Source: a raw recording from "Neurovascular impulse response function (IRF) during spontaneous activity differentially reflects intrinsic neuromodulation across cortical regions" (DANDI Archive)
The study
The authors image the dorsal cortex of awake, head-fixed mice during spontaneous activity, to ask whether the coupling between neuronal activity and haemodynamics depends on neuromodulation. Pupil, whisking and body movement track arousal.

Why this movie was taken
It is one of several control recordings with a mutant GRAB-NE sensor designed not to respond to norepinephrine. Female C57BL/6 mouse, no stimulus; cranial windows over both hemispheres, anterior up, though the picture may be rotated or mirrored. Left panel: mutant GRAB-NE fluorescence, corrected by the authors for haemoglobin absorption (vessel artefacts can remain), -3.0 to +3.6% dF/F. Right panel: same field, total haemoglobin (blood volume, from reflectance), -3.3 to +4.1 uM. Brighter means above each pixel's clip median; outside exposed cortex is black. Calcium is not shown. The clip covers 0-54 s, 0.3 s per frame; alternate frames are interpolated. Smoothed; single cells not resolved; motion and bleaching not corrected for the clip. Pupil (recording median 35% of eye diameter) averaged 49 at 10-12 s, 43 at 24-26 s and 52 at 52-54 s; body movement was highest at 10-12 s and 52-54 s. Scale not recorded.

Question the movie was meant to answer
Does the mutant sensor's signal change during spontaneous activity, and how does any change relate in time and place to blood volume and behaviour?

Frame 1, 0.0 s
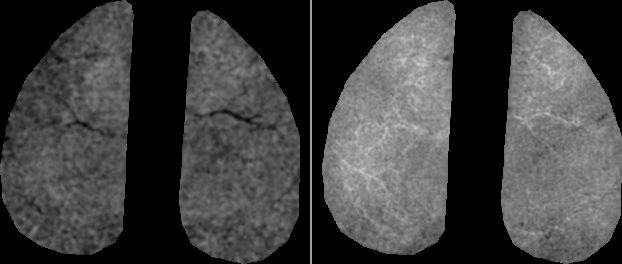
The dorsal cortex of an awake mouse is being watched through two linked systems. Axons from the locus coeruleus spread across both hemispheres and release norepinephrine when arousal rises. The pial arteries branch over the surface and feed penetrating arterioles and capillaries, and their smooth muscle sets local blood volume under the influence of neurons, astrocytes and norepinephrine itself, which can constrict them. Normal GRAB-NE brightens when norepinephrine binds; this mutant should not, so any change it shows probably comes from something else, such as haemoglobin absorbing light, tissue autofluorescence or movement. The test is whether the sensor stays flat while the animal's arousal and blood volume fluctuate.

At the start, with the pupil slightly below its recording median, the cortex carries about 0.5 uM more blood than its typical level. The excess is clearest in a trunk running to the midline in each hemisphere, probably a vein because it thickens toward the sagittal sinus, and in a laterally fed arterial network of one hemisphere; the other hemisphere's arteries sit near their median. The mutant sensor is fairly even across the tissue, about 0.9% below its median. Its clearest departures are dark lines along the same midline trunks, matching vessels that are bright for haemoglobin. That match suggests absorption left uncorrected where blood is concentrated, rather than low norepinephrine. One frame cannot show whether the faint parenchymal dimness follows blood volume.

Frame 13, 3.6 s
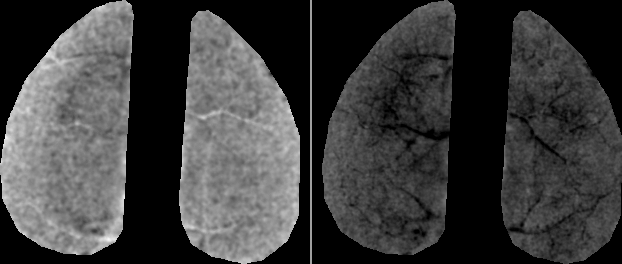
Blood volume across both hemispheres dips slightly, rises to about 1.4 uM above median near 2.4 s, then falls by about 3 uM in 1.2 s, leaving the cortex well below its clip median by 3.6 s. The loss is deepest in the midline trunks, about 3 uM below their median, then in the arteries and one hemisphere's anterior-middle cortex. Pial arteries may constrict, perhaps under norepinephrine: the pupil widens a little, from 33 to 36%, and body movement is above its recording median. Yet a loss deepest in the trunks could as well be drainage, a venous pressure change or brain movement.

The mutant sensor does not stay flat. It dims to about 1.5% below median, brightens by 1.8 s, and ends about 0.6% above median as haemoglobin falls, highest along the lateral margins. Because this sensor should not bind norepinephrine, the rise probably reflects incomplete haemoglobin correction, autofluorescence or movement.

My earlier absorption explanation is incomplete: sensor and blood volume rise together before diverging, and at 3.0 s the midline trunks are bright in both. Correction that overshoots, or tissue displacement, would fit that better than simple residual absorption.

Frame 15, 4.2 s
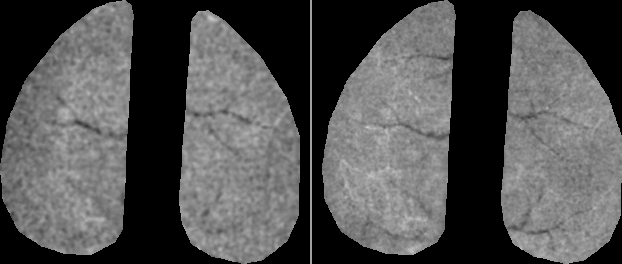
Blood returns to the cortex about as quickly as it left. In roughly 0.6 s, tissue in both hemispheres goes from well below its median to about 0.7 uM above it, with fine vessels brightest in the middle and posterior part of one hemisphere. The large midline trunks stay below their median, so tissue and small vessels recover ahead of them. They may be slower-changing veins, or vessels slightly displaced.

The mutant sensor splits by region. Along the lateral margins it falls from about 1% above median to about median as blood returns, whereas medial tissue rises from about 0.1-0.4 to 0.5%. Its vessels lose their brightness, one midline trunk turning dark. Release and clearance of norepinephrine should not drive this sensor, and changes of opposite sign in neighbouring regions point to uneven haemoglobin correction or brain movement.

So fast a rebound weakens my constriction explanation: arteriolar muscle usually acts over a second or more. Body movement averages 4.1 mV over 4-6 s, more than twice its recording median, so movement is likely to contribute. Images are also taken only every 0.6 s, and mice can breathe at about 2.5 Hz (PMC6893036), so breathing or pulse could appear here as false slower swings.

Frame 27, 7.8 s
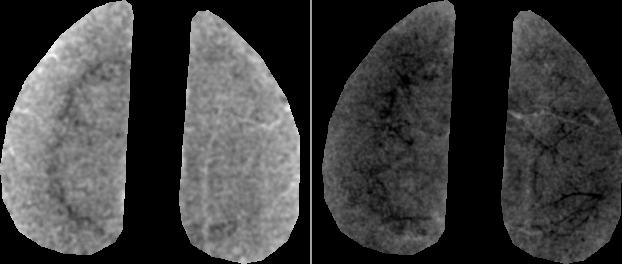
Blood volume swings twice more: it is below median at 5.4-6.0 s, above it at 6.6 s, then about 1.6 uM below by 7.8 s. Body movement averages 4.1 mV over 4-6 s and the pupil then widens to 42%. The trunks that thicken toward the midline, probably veins draining to the sagittal sinus, empty by 6.0 s while arteries change little; in other awake mice such draining veins lose haemoglobin early in locomotion (PMC11931294). At 6.6 s a laterally fed network in one hemisphere, probably middle cerebral artery branches, fills with medial-middle tissue while anterior cortex gains little. By 7.8 s the arteries are deeply depleted, while one venous trunk stays much fuller. Loss this selective for arteries revives the constriction explanation I had weakened, although paired bright and dark vessel edges at 4.8 s show that movement also contributes.

The mutant sensor flashes along the venous trunks at 5.4 s, with venous haemoglobin near median, and the flash fades by 6.0 s, so it is probably failed haemoglobin correction. Tissue signal rises to about 1.2% at 6.0 s and stays raised when blood returns at 6.6 s, so it follows the movement rather than blood volume. By 7.8 s it is highest laterally, and a dim arc within one hemisphere roughly follows its deepest blood loss, hinting at local overcorrection.

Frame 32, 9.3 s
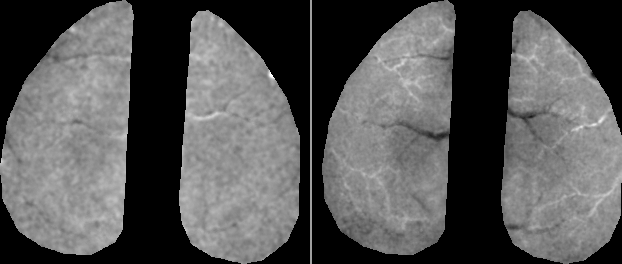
The cortical arteries refill from their lateral feeding ends inward, while the veins are still emptying. The laterally fed branches, about 2.2 uM below median at 7.8 s, are back near median by 9.0 s, when the medial branches are still 1-1.4 uM below; the brightening reaches these finer branches toward 9.3 s. Tissue recovers anteriorly and laterally before the midline and posterior cortex. The midline trunks do the reverse, falling to about 3 uM below median at 9.0 s and only partly refilling by 9.3 s. The arterial order fits arteriolar muscle relaxing after constriction. The veins may be receiving the earlier loss about a second late, or emptying as movement builds: body movement averages 3.0 mV over 8-10 s with the pupil at 39%, and locomotion lowers haemoglobin early in such draining veins (PMC11931294). Displacement alone would hardly produce this order.

The mutant sensor drops to about median by 8.4 s, when blood has barely begun returning, then rises to about 0.7% as blood returns, so it is not a simple inverse of blood volume. Its venous trunks darken before most of their haemoglobin is lost, and one then turns bright. Shifting venous oxygenation that the correction handles imperfectly is a possible cause.

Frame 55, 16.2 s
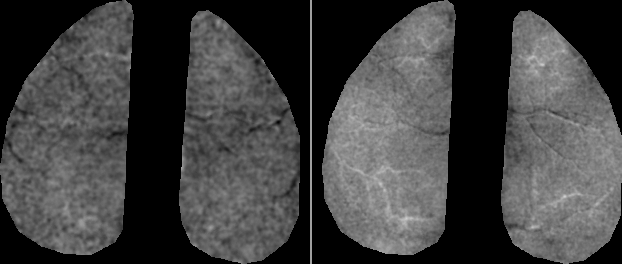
Around the movement bout at 10-12 s the cortex fills everywhere at 9.6 s, then its midline veins empty to about 2.5 uM below median by 10.2-11.4 s. Such an early fall in draining veins is known at locomotion onset and may make space for arterial blood (PMC11931294). By 12.0 s arterial branches of one matching middle territory in each hemisphere fill while anterior and posterolateral tissue is low; locomotion in other mice raises blood volume in forelimb and hindlimb cortex but not frontal cortex (PMC6893036). Veins swell strongly by 12.6 s. This order suggests functional hyperaemia, though neuronal activity is not shown. Tissue then falls below median during 13.2-14.4 s, veins losing less, perhaps through constriction, and refills by 15.0-16.2 s.

The mutant sensor's tissue signal stays raised from 9.0 to 12.6 s, peaking about 1.2% above median at 11.4 s with the pupil at 49%. It remains raised when blood fills at 12.6 s, rebounds briefly at 13.8 s, and is about 1% below median by 15.6 s as the pupil narrows to 36%. Its veins are bright while venous blood is low (10.2-11.4 s) and very dark at 14.4-15.6 s; undercorrected absorption or oxygenation could contribute. A faint sensor patch overlies one hyperaemic territory. A behaviour-linked rise thus occurs without norepinephrine sensing.

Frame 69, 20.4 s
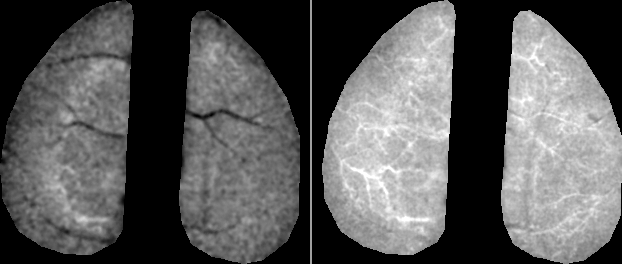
The cortex runs another full fill-and-drain cycle, with the arteries again slightly ahead. The posterior-lateral arteries that were refilling at 16.2 s are followed by tissue and arteries at 16.8 s, then by the midline veins, which peak near 17.4 s as tissue begins to fade. Arteries are at or below median by 18.6 s while veins stay full. By 19.8 s, medial tissue in both hemispheres has lost blood. Then laterally fed branches and tissue fill strongly within about 0.6 s, to 2 uM above median. The animal is fairly quiet, with the pupil narrowing to 31%, so this swing needs no strong arousal. It is faster than typical vasomotion, which cycles in roughly ten seconds, and its speed leaves room for pressure changes or breathing sampled too slowly to resolve.

The mutant sensor now follows arterial blood volume: arteries and medial tissue dim together at 19.8 s, and by 20.4 s posterior arteries and the arc that was dim at 7.8 s brighten. This supports local overcorrection. Veins instead are dark at 19.2 and 20.4 s but near median at their 17.4 s peak, consistent with oxygenation mattering. The raised tissue signal during the 13.8 s blood loss was therefore not a fixed inverse relationship.

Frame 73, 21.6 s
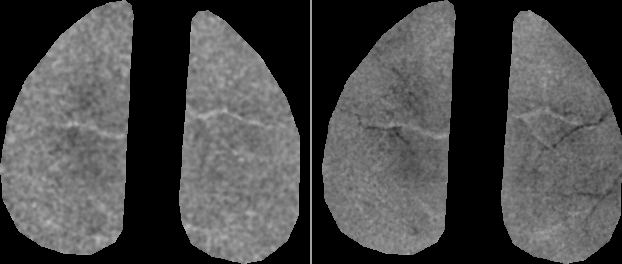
The cortex empties the surge almost as fast as it filled, with the veins trailing the arteries. At 20.4 s arteries, tissue and veins are all full. By 21.0 s arteries have lost more than half their excess while the mid-hemisphere veins and their tributaries keep most of theirs and stand out. By 21.6 s the laterally fed middle branches in both hemispheres are below median, yet the venous trunks still hold slightly extra blood. Posterior-lateral arteries of one hemisphere lose their excess more slowly, and tissue loss is deepest in its medial territories. Neighbouring arteries and veins draining at different rates suggests arterial constriction followed by delayed venous drainage, although a pressure swing could contribute. The animal is quiet, with body movement at its recording median and the pupil at 31%, so a movement bout is not needed to explain it.

The mutant sensor's veins flip from dark to bright by 21.0 s and stay bright as venous volume declines. Better-oxygenated blood arriving after the arterial surge could explain this. Sensor signal rises slightly across most tissue as blood leaves, but stays near median over the medial territories losing most, so general inverse and local positive relations coexist. Neither should reflect norepinephrine, and imperfect correction remains likely.

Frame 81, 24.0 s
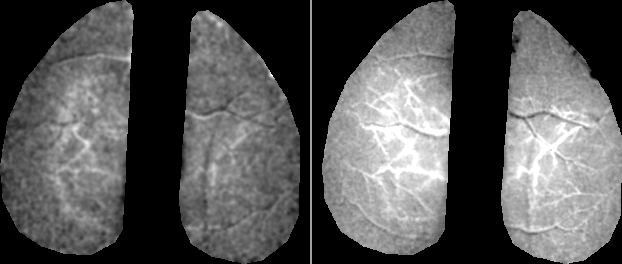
The cortex empties its midline veins during a movement bout, then sends blood into matching medial-middle territories of both hemispheres. Body movement averages 4.4 mV over 22-24 s. Arteries are low first, then the veins fall to more than 3 uM below median by 22.8 s and stay there at 23.4 s while arteries already recover. Reduced inflow may contribute, but an early fall in draining veins is also known at locomotion onset (PMC11931294). By 23.4 s a few medial arterial branches are filling, and by 24.0 s they and the tissue between them are strongly engorged, while anterior cortex stays near median. Filling that appears first in medial branches, unlike the 9 s refill, suggests local dilation resembling the response at 12 s. The pupil widens from 33 to 43% across this time, though neuronal activity is not shown. Paired bright and dark vein edges at 23.4 s mean brain movement also contributes.

The mutant sensor is low until 22.8 s, then rises briefly everywhere to about 0.7% at 23.4 s, before the engorgement, with its veins bright. At 24.0 s its signal stays raised over the engorged arteries and territories but drops around them. Such artery-shaped signal favours overcorrection over autofluorescence, and cannot be read as norepinephrine.

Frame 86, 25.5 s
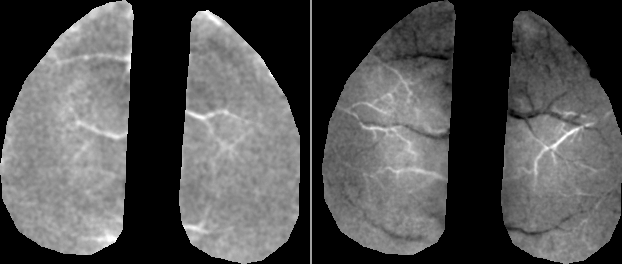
The cortex withdraws blood from its anterior part while keeping it in the matching medial-middle territories. Anterior tissue falls more than 1 uM below median by 24.6 s and posterior and lateral tissue returns to about median, but the middle arteries stay engorged, narrowing only gradually. Their medial ends and the tissue between them fade first, leaving the lateral feeding branches fullest at 25.5 s. This contrast supports local dilation, probably functional hyperaemia after the movement bout, with frontal blood loss alongside; locomotion elsewhere raises blood volume in forelimb and hindlimb cortex but not frontal cortex (PMC6893036). The response at 12 s led to full venous swelling, but here the veins of one hemisphere and the anterior vein remain depleted, and the other's mid-hemisphere vein only returns to about median.

The mutant sensor's veins, already partly bright, brighten further to 2-3% above median by 24.6-25.2 s although most venous haemoglobin is low. Better-oxygenated blood draining from the hyperaemic tissue could explain this as well as volume, though movement may contribute. The artery-shaped sensor signal weakens as the arteries empty, supporting overcorrection. Sensor signal over the whole tissue rises to about 0.8% by 25.2-25.5 s with the pupil at 43%, without norepinephrine sensing.

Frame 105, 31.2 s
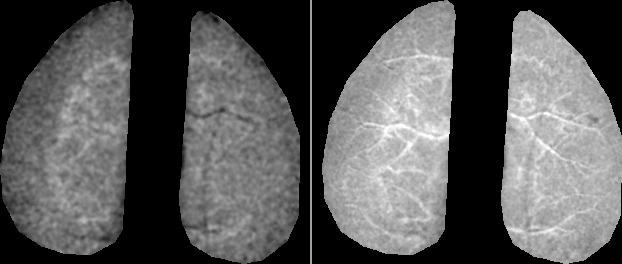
The cortex ends the focal hyperaemia by draining almost everywhere by 26.4 s; only lateral feeding arteries keep some excess, and the midline veins are deeply depleted. This suggests constriction or falling pressure overtook the local dilation. Tissue, arteries and veins then refill together by 27.6 s, the veins reaching slightly above median, and all are low again by 28.2-28.8 s. Middle arteries are still low at 30.0 s and the veins at 30.6 s, but by 31.2 s everything fills together in both hemispheres. That surge falls in a window of strong body movement (4.2 mV over 30-32 s, from 1.8 before), so a movement-linked pressure or venous change is likely, although an arterial surge missed between images is possible.

The mutant sensor's veins are dark at 27.0 s, bright at 28.2 s and dark again by 29.4 s. Venous haemoglobin is low at all three times and briefly raised at 27.6 s between them, so volume alone cannot explain the sign; oxygenation lagging each tissue swing might, though movement remains possible. At 30.0 s the sensor dims along a depleted artery, and at 31.2 s tissue dims laterally but stays relatively raised in medial-middle territory, again consistent with uneven correction rather than norepinephrine.

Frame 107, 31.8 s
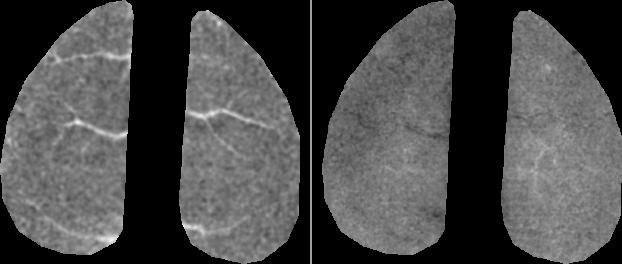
The cortex loses its brief blood excess from tissue, arteries and midline veins together, within about 0.6 s. The window includes strong body movement, averaging 4.2 mV over 30-32 s, while the pupil stays at 35%. Because veins and arteries both filled and emptied within one sampling step, their order cannot be read here; a passive pressure or breathing-related swing with some brain movement is the simplest explanation. Emptying is uneven: anterior and lateral tissue in one hemisphere falls slightly below its median, while posterior-medial tissue stays near median and a few small medial branches across the midline keep a slight excess.

The mutant sensor's veins turn bright in both hemispheres, including one that was dark at 31.2 s, yet venous haemoglobin ends only slightly low. Volume alone hardly explains so strong a flash; oxygenation remains possible, but such synchrony also suits movement or pressure. Sensor signal in lateral tissue recovers as blood leaves and the medial patch fades, again without norepinephrine sensing.

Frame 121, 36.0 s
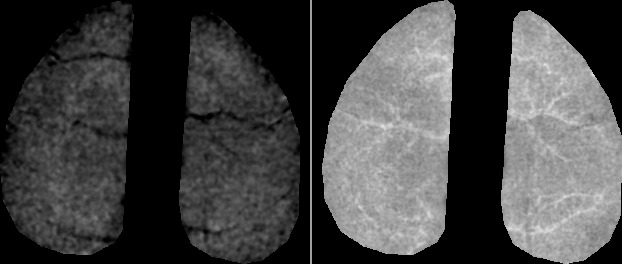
The cortex empties its arteries, then refills from the anterior and posterior-lateral territories until nearly all of it is engorged. Veins swell by 32.4 s while arteries fall, and arteries reach their lowest, about 1.6 uM below median, at 33.6 s. Because this venous swelling follows the 31.2 s surge, an arterial contribution to that surge remains possible. Posterior-lateral arteries fill by 34.8 s, yet a neighbouring middle branch in one hemisphere stays depleted through 35.4 s. Such selectivity suggests local differences in arteriolar tone, not pressure alone. The animal is quiet, with body movement near its median and the pupil narrowing to 32%.

The mutant sensor dims over depleted medial territory at 33.6 s, including the recurring arc, supporting local overcorrection. Its veins darken by 33.6-34.2 s and stay dark as venous blood goes from slightly low to raised, so less-oxygenated blood draining after the arterial depletion may contribute. By 36.0 s sensor signal is deeply low throughout, about 1.4% below median and lowest at the window margins. Undercorrected absorption could contribute, but the larger filling at 31.2 s left tissue signal near its median, so volume alone is insufficient. Norepinephrine loss should not cause this drop.

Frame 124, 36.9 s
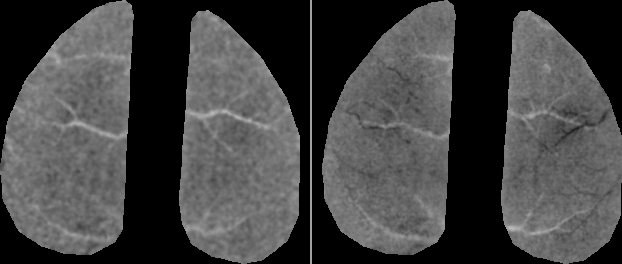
The cortex starts emptying its arteries while its veins still hold the surge. Laterally fed middle branches, already weakly filled at 36.0 s, are slightly below median by 36.6 s and clearly depleted by 36.9 s. Posterior-lateral arteries keep their excess longer, losing it by 36.9 s, and tissue falls from engorged to slightly below median, most deeply in the medial-middle territories. The midline veins stay bright beside these dark arteries. This staggered, vessel-selective loss suggests arteriolar constriction with drainage lagging, as at 21.0-21.6 s, although the rapid tissue fall leaves room for a pressure swing. Body movement is at its recording median and the pupil at 34%, so neither a movement bout nor rising arousal accompanies it.

The mutant sensor rebounds across both hemispheres as blood leaves, reaching about median by 36.6 s and slightly above it laterally by 36.9 s. Its veins flip from dark to bright with venous haemoglobin still high, so volume alone cannot explain them; better-oxygenated blood arriving after the surge probably contributes, though movement remains possible. Sensor signal stays relatively dim over the most depleted medial territories, again suggesting uneven correction rather than norepinephrine.

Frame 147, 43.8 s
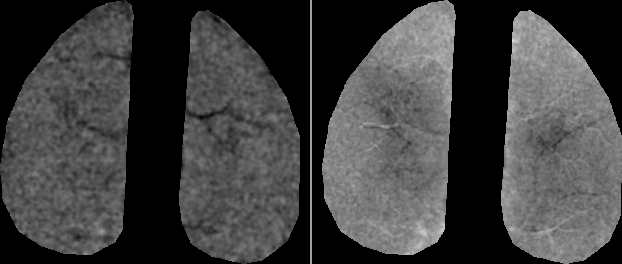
The cortex fills and empties in unequal regional waves, with the matching medial-middle territories often out of step with their surroundings. After a deep arterial loss at 37.2 s and a refill at 38.4 s, middle arteries are low again by 39.0-39.6 s, when the midline veins have only just lost their excess. By 40.2 s those veins are 1-1.5 uM below median, just as posterior-lateral arteries of one hemisphere engorge. The middle arteries fill strongly by 40.8 s, probably as their arterioles relax. Nearly all tissue is drained by 42.6 s, then anterior tissue recovers well above median by 43.8 s while the medial-middle territories only reach their median and their arteries stay below it. This matched bilateral selectivity favours local arteriolar tone superimposed on a global constriction or pressure swing. The pupil stays near 33%; body movement rises modestly, to 3.1 mV over 40-42 s.

The mutant sensor is low at 40.2 s, nearer median during the 40.8-41.4 s filling, raised laterally at 42.6 s and low again by 43.8 s, so only part of this is an inverse relation. Bright medial arterial spots at 41.4 s and the dim arc at 42.6 s follow blood locally, as overcorrection would. Sensor veins are dark with venous haemoglobin raised at 38.4 s and low at 40.2 s, so oxygenation or movement must contribute.

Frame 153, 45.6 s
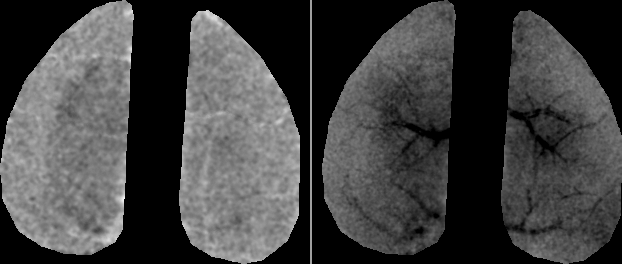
The cortex drains again, and the loss passes from arteries to veins. The medial-middle arteries, already low at 43.8 s, empty further. By 45.0 s their lateral feeding branches and the surrounding tissue have also lost blood, while anterior tissue falls later. The midline veins slip only slightly below median by 45.0 s, then empty abruptly in both hemispheres by 45.6 s, to about 3 uM below, when the lateral arterial branches are just beginning to recover. This order fits arteriolar constriction starting in the matching middle territories and cutting venous supply. The abrupt venous collapse could also include a venous pressure change. Body movement averages 2.2 mV over 44-46 s with the pupil at 32%, so arousal is low so far.

The mutant sensor rises from low to about 0.5% above median as blood leaves, most strongly laterally. Its veins turn from dark to bright by 45.0 s, when venous haemoglobin is only slightly reduced, and the brightness does not grow in proportion when they empty, so venous volume alone cannot drive it; better-oxygenated blood from the preceding filling might. The recurring dim arc returns over depleted tissue, supporting local overcorrection without norepinephrine sensing.

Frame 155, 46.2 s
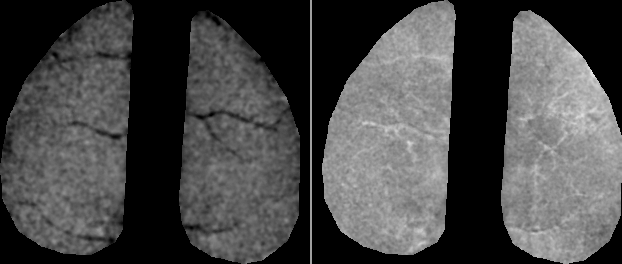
The cortex regains blood in tissue, small arteries and midline veins together, within about 0.6 s. Tissue in both hemispheres goes from about 1 uM below to 1 uM above median, most strongly along one anterolateral margin, where laterally fed branches brighten. The middle territory between one hemisphere's venous branches lags a little. The deeply emptied veins swing from about 3 uM below to 1.5 uM above median in the same step, without trailing the arteries, so their collapse at 45.6 s may have been more a venous pressure swing, perhaps breathing-related, than constriction cutting supply as I proposed. Body movement averages 3.9 mV over 46-48 s against 2.2 mV before, so a movement bout may be starting to act on venous pressure.

The mutant sensor plunges from raised to about 0.7% below median everywhere, lowest at the window margins, and the dim arc disappears. Its veins turn very dark as their haemoglobin rises, so undercorrected absorption could contribute, although at 36.6 s they were bright with equally raised venous blood; oxygenation or movement must matter too. So large and fast a fall, at 36.0 s as here, would mimic norepinephrine loss in a working sensor.

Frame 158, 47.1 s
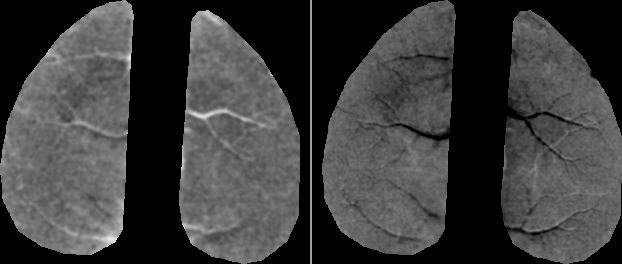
The cortex's midline veins empty ahead of its arteries, the reverse of the usual order, as body movement rises (3.9 mV over 46-48 s, from 2.2 mV). The trunks in both hemispheres fall from above median to nearly 3 uM below it by 46.8 s, while a middle arterial network between and behind the venous branches in one hemisphere keeps about its usual volume. Tissue falls only about 0.4 uM below median, most in one hemisphere's anterior-medial territory. Arterial constriction at this moment cannot easily explain veins leading. Awake mice show just this early haemoglobin fall in the large draining veins at locomotion onset, possibly making space for arterial dilation (PMC11931294); a breathing-related pressure swing or the late arrival of the 43.8-45.0 s arterial depletion could add to it.

The mutant sensor first falls further, to about 1.1% below median at 46.8 s, although tissue blood is already leaving, and only then begins to recover, so it is not a simple inverse. Its veins show paired dark and bright edges at 46.8 s and turn bright by 47.1 s as they lose haemoglobin; movement and undercorrected absorption could both contribute. The anterior-medial patch dims with its blood, again suggesting local overcorrection rather than norepinephrine.

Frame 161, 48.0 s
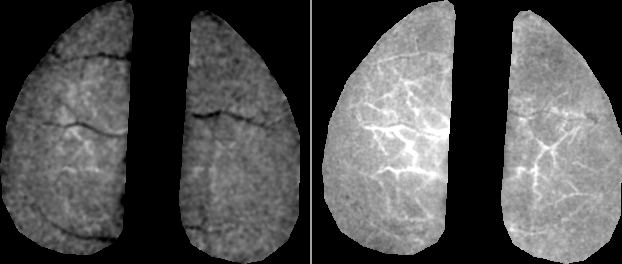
The cortex sends blood into the matching medial-middle territories of both hemispheres, much as it did at 24.0 s and again during a movement bout (3.9 mV over 46-48 s). Blood volume falls slightly further at 47.4 s, with the veins at their emptiest. Medial arterial branches then fill beside still-depleted midline veins and by 48.0 s are strongly engorged in one hemisphere and less so in the other. Surrounding tissue rises too, but anterior cortex gains less. Filling centred on medial branches rather than the lateral feeding ends suggests local arteriolar dilation, probably functional hyperaemia. Neuronal activity is not shown, and the speed leaves room for an added pressure rise. The veins, which stay dark beside bright arteries on the way up, are themselves well above median by 48.0 s, so venous outflow follows within about half a second.

The mutant sensor falls from raised to about 0.6% below median across most tissue, and its veins flip from bright to dark as they fill. It stays bright along the engorged medial arteries, repeating the artery-shaped signal of 24.0 s. One blood surge thus produces opposite sensor changes in different places, which favours spatially uneven haemoglobin correction over norepinephrine sensing.

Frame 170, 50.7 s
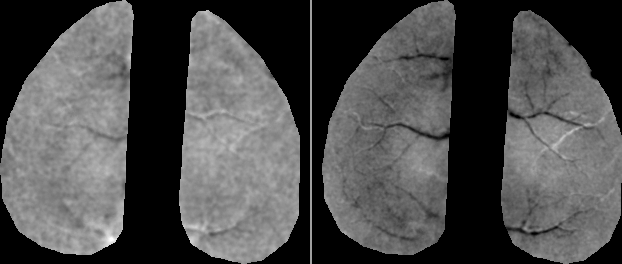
The cortex completes a focal hyperaemia, then withdraws its blood unevenly. The medial-middle territory of one hemisphere peaks near 48.6 s, with its partner's arteries also strongly engorged. Anterior and lateral tissue returns to median or slightly below by 49.2-49.8 s, while the medial territories stay fuller and their arteries narrow gradually, one lateral feeding branch last. This persistence supports local dilation after the movement bout, against a wider constriction or pressure fall; the pupil is now at 43-44%. The midline veins swell with the tissue, peaking 3-4 uM above median at 48.6 s and staying about 2 uM above at 49.8 s, so the inflow does drain through them, unlike the weaker venous response after 24.0 s. They then empty abruptly by 50.7 s as body movement resumes (3.8 mV over 50-52 s).

The mutant sensor brightens along the engorged arteries and in an arc within the fuller hemisphere at 48.6 s, consistent with local overcorrection. Tissue signal is then mostly raised, by about 0.5-0.9%, from 49.8 s. Its veins are bright at 48.6-49.2 s although full of blood, perhaps carrying better-oxygenated blood, and dark at 50.4 s. At 50.7 s one hemisphere's vein is bright and the other's dark although both are depleted, so volume alone fails; movement may contribute.

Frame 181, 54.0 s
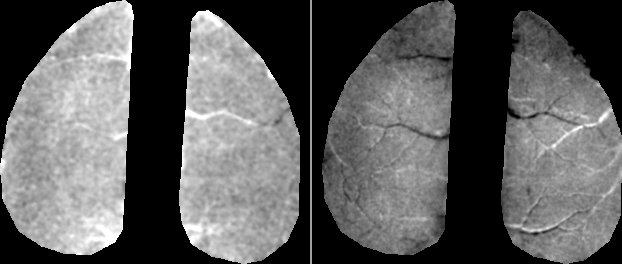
The cortex loses blood almost everywhere by 52.2 s, most deeply anteriorly, then refills through its lateral arteries during 52-54 s, when body movement averages 4.9 mV and the pupil 52%. Fine branches in one hemisphere's anterior-middle territory fill by 52.8 s. By 54.0 s the other hemisphere's middle and posterior feeding arteries are strongly engorged and tissue is near median, except anteriorly, while the midline veins lag, depleted by 3 uM or more from 51 to 53.4 s. Venous depletion with arterial filling matches locomotion in other mice, where the draining veins lose haemoglobin early (PMC11931294). Arousal-linked constriction may add to it, although norepinephrine is not measured; paired bright and dark vessel edges at 53.4 s show that the brain also moved.

The mutant sensor rises as blood falls but keeps climbing, from 1.1% at 52.2 s to 2.0% at 53.4 s, while blood returns, and is still 1.6% above median at 54.0 s. Instantaneous blood volume therefore cannot explain it; movement, oxygenation errors or metabolic autofluorescence could. Its veins stay bright throughout. The engorged lateral artery is now dim at the margin, so my local overcorrection explanation does not hold consistently. In a working sensor, this sustained rise during movement could be mistaken for norepinephrine release.

